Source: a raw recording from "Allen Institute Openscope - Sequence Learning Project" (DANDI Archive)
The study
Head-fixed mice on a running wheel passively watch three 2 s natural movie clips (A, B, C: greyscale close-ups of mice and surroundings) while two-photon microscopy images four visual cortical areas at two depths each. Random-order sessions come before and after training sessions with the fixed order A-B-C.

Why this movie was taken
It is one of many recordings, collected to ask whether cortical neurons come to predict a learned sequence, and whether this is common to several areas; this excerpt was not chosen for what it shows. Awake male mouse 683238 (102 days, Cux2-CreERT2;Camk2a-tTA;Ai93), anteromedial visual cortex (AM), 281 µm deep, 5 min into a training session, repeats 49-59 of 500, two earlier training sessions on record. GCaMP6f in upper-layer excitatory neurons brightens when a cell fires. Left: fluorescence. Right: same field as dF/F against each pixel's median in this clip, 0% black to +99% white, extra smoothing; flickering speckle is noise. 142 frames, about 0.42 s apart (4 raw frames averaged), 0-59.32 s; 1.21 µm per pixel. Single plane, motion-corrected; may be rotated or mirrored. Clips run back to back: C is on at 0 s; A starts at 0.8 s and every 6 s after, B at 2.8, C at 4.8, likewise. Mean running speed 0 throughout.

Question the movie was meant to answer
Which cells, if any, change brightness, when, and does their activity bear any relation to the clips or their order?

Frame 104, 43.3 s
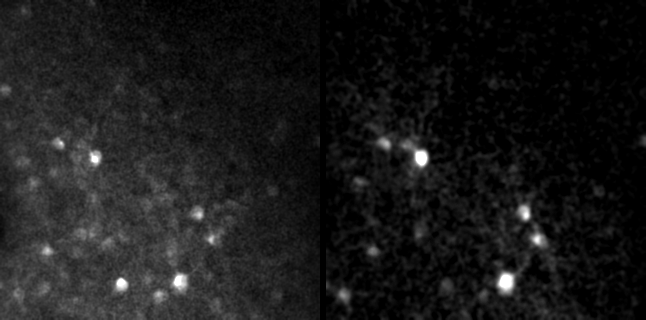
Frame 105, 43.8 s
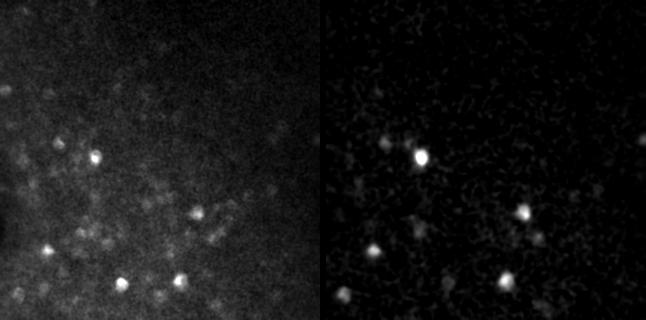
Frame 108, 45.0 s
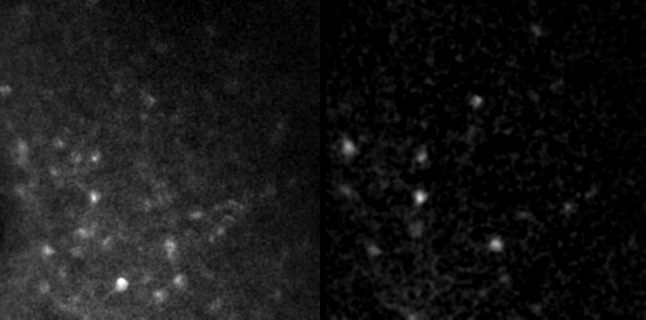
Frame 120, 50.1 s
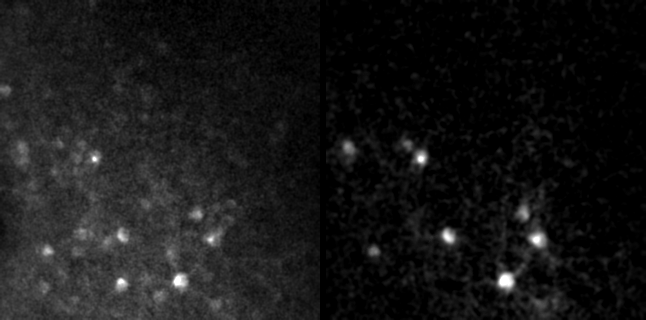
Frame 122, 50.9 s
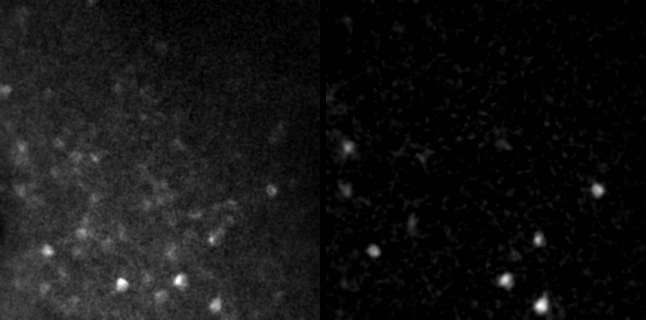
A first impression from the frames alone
Nearly the same five-cell group fires in two consecutive A clips at different latencies. Seen: at 43.3 s (0.5 s into A) and 50.1 s (1.3 s into A), five somas at matching positions are raised together. They are the small bright soma and its weaker neighbour, the two right-hand cells, and the lower strong soma. Three of the five positions were also raised at 32.0 s. The notes stressed varying participants and did not link these frames. Inference: a recurring ensemble may be recruited as a unit, with onset shifting by most of a second. That fits recurrently coupled cells triggered during A better than independent image-locked responses. Shared neuropil or a common out-of-focus source could contribute.

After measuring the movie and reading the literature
Five cells co-active in two showings of A
In one minute of imaging, the same five brain cells were bright together in 2 of 10 showings of a movie clip; three of them rose later the second time but two did not, and no such grouping appeared in one-minute excerpts from two other recordings of the same cells, so this looks like a passing shared fluctuation rather than a proven team.

The claim has two parts: five neurons in mouse AM take part in two showings of clip A together, and they do so as a unit whose onset slides.

Tests that could not be run come first. Only ten showings of A are in this excerpt. Eye position, pupil, the session's grey-screen period and any measure of coupling are missing. The cause is therefore untested.

The first part is seen. In 2 of 10 A clips, five of five somas are above baseline together, in 5 of 142 frames, and nowhere else. Drift, neuropil and dendritic bleed do not explain it. The brighter neighbour in the upper left belongs to the first event only; the dimmer ring cell recurs.

The second part fails as stated. By half-maximum, three of five cells rise 0.5-0.8 s later in the second clip and two do not. For one of the three the answer depends on the measure.

Is the sharing above each cell's own rate in A? Activity rises in the second half, so shuffles must stay within it. Searching all late pairs and five thresholds gives p=0.0027, carried by z>5 and z>6; z>3, z>4 and z>8 are not significant. Among 24 clip-by-half blocks in four movies, this and one other stand out, so across blocks it is about 0.1. The late half was also chosen after the fact. Independent responses are therefore less likely than shared fluctuation, but a group is not established. A clip preference reaches p<0.05 for only one of five cells.

Against a simple common gain, correlation stays at 0.47 after regression on the other cells, and outside the two events it remains slightly above chance in the late half. Against a stable group, the same cells, matched in two other recordings, never show three of five together, although several were quiet there.

Could processing produce it? Averaging four raw frames (0.42 s) merges cells that fire at different times into one frame and limits latency; it cannot create five rises in two clips. The dF/F baseline is the median of this minute, which affects amplitudes. Choosing one minute of a session can make a passing fluctuation look special. A single plane hides cells above and below.

I prefer a passing shared fluctuation (about 60%, inferred). The nearest paper opened, PMC8376248, describes transient ensembles in layer 2/3; partly delayed onset in two clips is all that is left, and too few events support it. No paper from this dataset was found.

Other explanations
1) Transient group recruited as a unit with a sliding onset: about 20%. For: the corrected sharing test (0.0027); outside the two events late pairwise r is 0.123 against a late-half shift null with 95th percentile 0.103 (p=0.03); 3 of 5 rise later together. Against: 2 of 5 do not shift; early-half r is -0.011; same-field mean r 0.06 and 0.07. Recurrent coupling cannot be measured here.
2) Independent image-locked responses with failures: about 12%. For: both events fall in A, but chance for two events is about 1 in 9, as A fills a third of the time. Against: the corrected sharing test, and 3 of 5 delayed.
3) Artefact: about 5%. Diffuse brightening is present, 5.6% and 3.2%, but ROI rises are 33-145% after subtraction; registration shift at most 0.2 px; R2 is 0.03 and -0.04 when S is 0.90 and 0.84.
4) Eye movement or pupil as cause of the fluctuation: not testable, no such data; running was 0. Remaining 3%: other.

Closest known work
Nearest opened: PMC8376248 (passages): layer 2/3 ensembles in awake mouse visual cortex, spontaneous and evoked, some stable, some transient and seen in one session only. Same: groups of co-active cells that can be absent on other days. Differs: gratings, 50 presentations, formal ensemble detection. What is left as new here is only a partly delayed onset in two A clips in AM, not tested further.
PMC8397750 (passages): V1 movie responses are episodes stable in time and variable in gain. Same: unreliable participation. Differs: timing is stable.
PMC4534383 (passages): shared variability as common gain plus additive offset with different weights per cell. Same: explains co-fluctuation without a dedicated group. Differs: stimuli and recording method.
PMC8322153 (passages): shared excitability warps evoked spike timing in rat somatosensory cortex. Differs: millisecond scale.
PMC8397766: not opened, search result only; drift of movie responses across sessions. Miller et al. 2014: not opened, known only as cited in PMC8376248.

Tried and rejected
Needed tests. Run: cell matching; neuropil subtraction; motion; dendritic bleed; repeat shuffles with search correction; clip preference per cell; onset by three measures; same cells on other days. Cannot be run: 500-repeat co-activity, grey-screen or spontaneous periods of this session, eye and pupil, any test of coupling.
Against the group: best-pair search at z>3, z>4, z>8 not significant (first version at z>4 p=0.17); five-cell late shuffle p=0.017 is biased by post hoc choice; no repeat in 2 of 2 same-field movies, although R1, P2b, S and others were nearly silent there (absence is weak evidence), and detectable transients exist (P1 1.22, neighbour P2 0.82).
Against my reading: the corrected z>6 test; r 0.47 after regression; r outside events above its null in the late half (p=0.03); weak clip preference; all-ten-cycle shuffle p=0.0002, which does not preserve the slow rise.
Positive control: B early in rec_16015748 shares 7 cells at z>4 (0 of 250 shuffles; also 0 of 400 for the whole movie).
My first statement that only two cells were delayed is withdrawn: by half-maximum it is three of five.

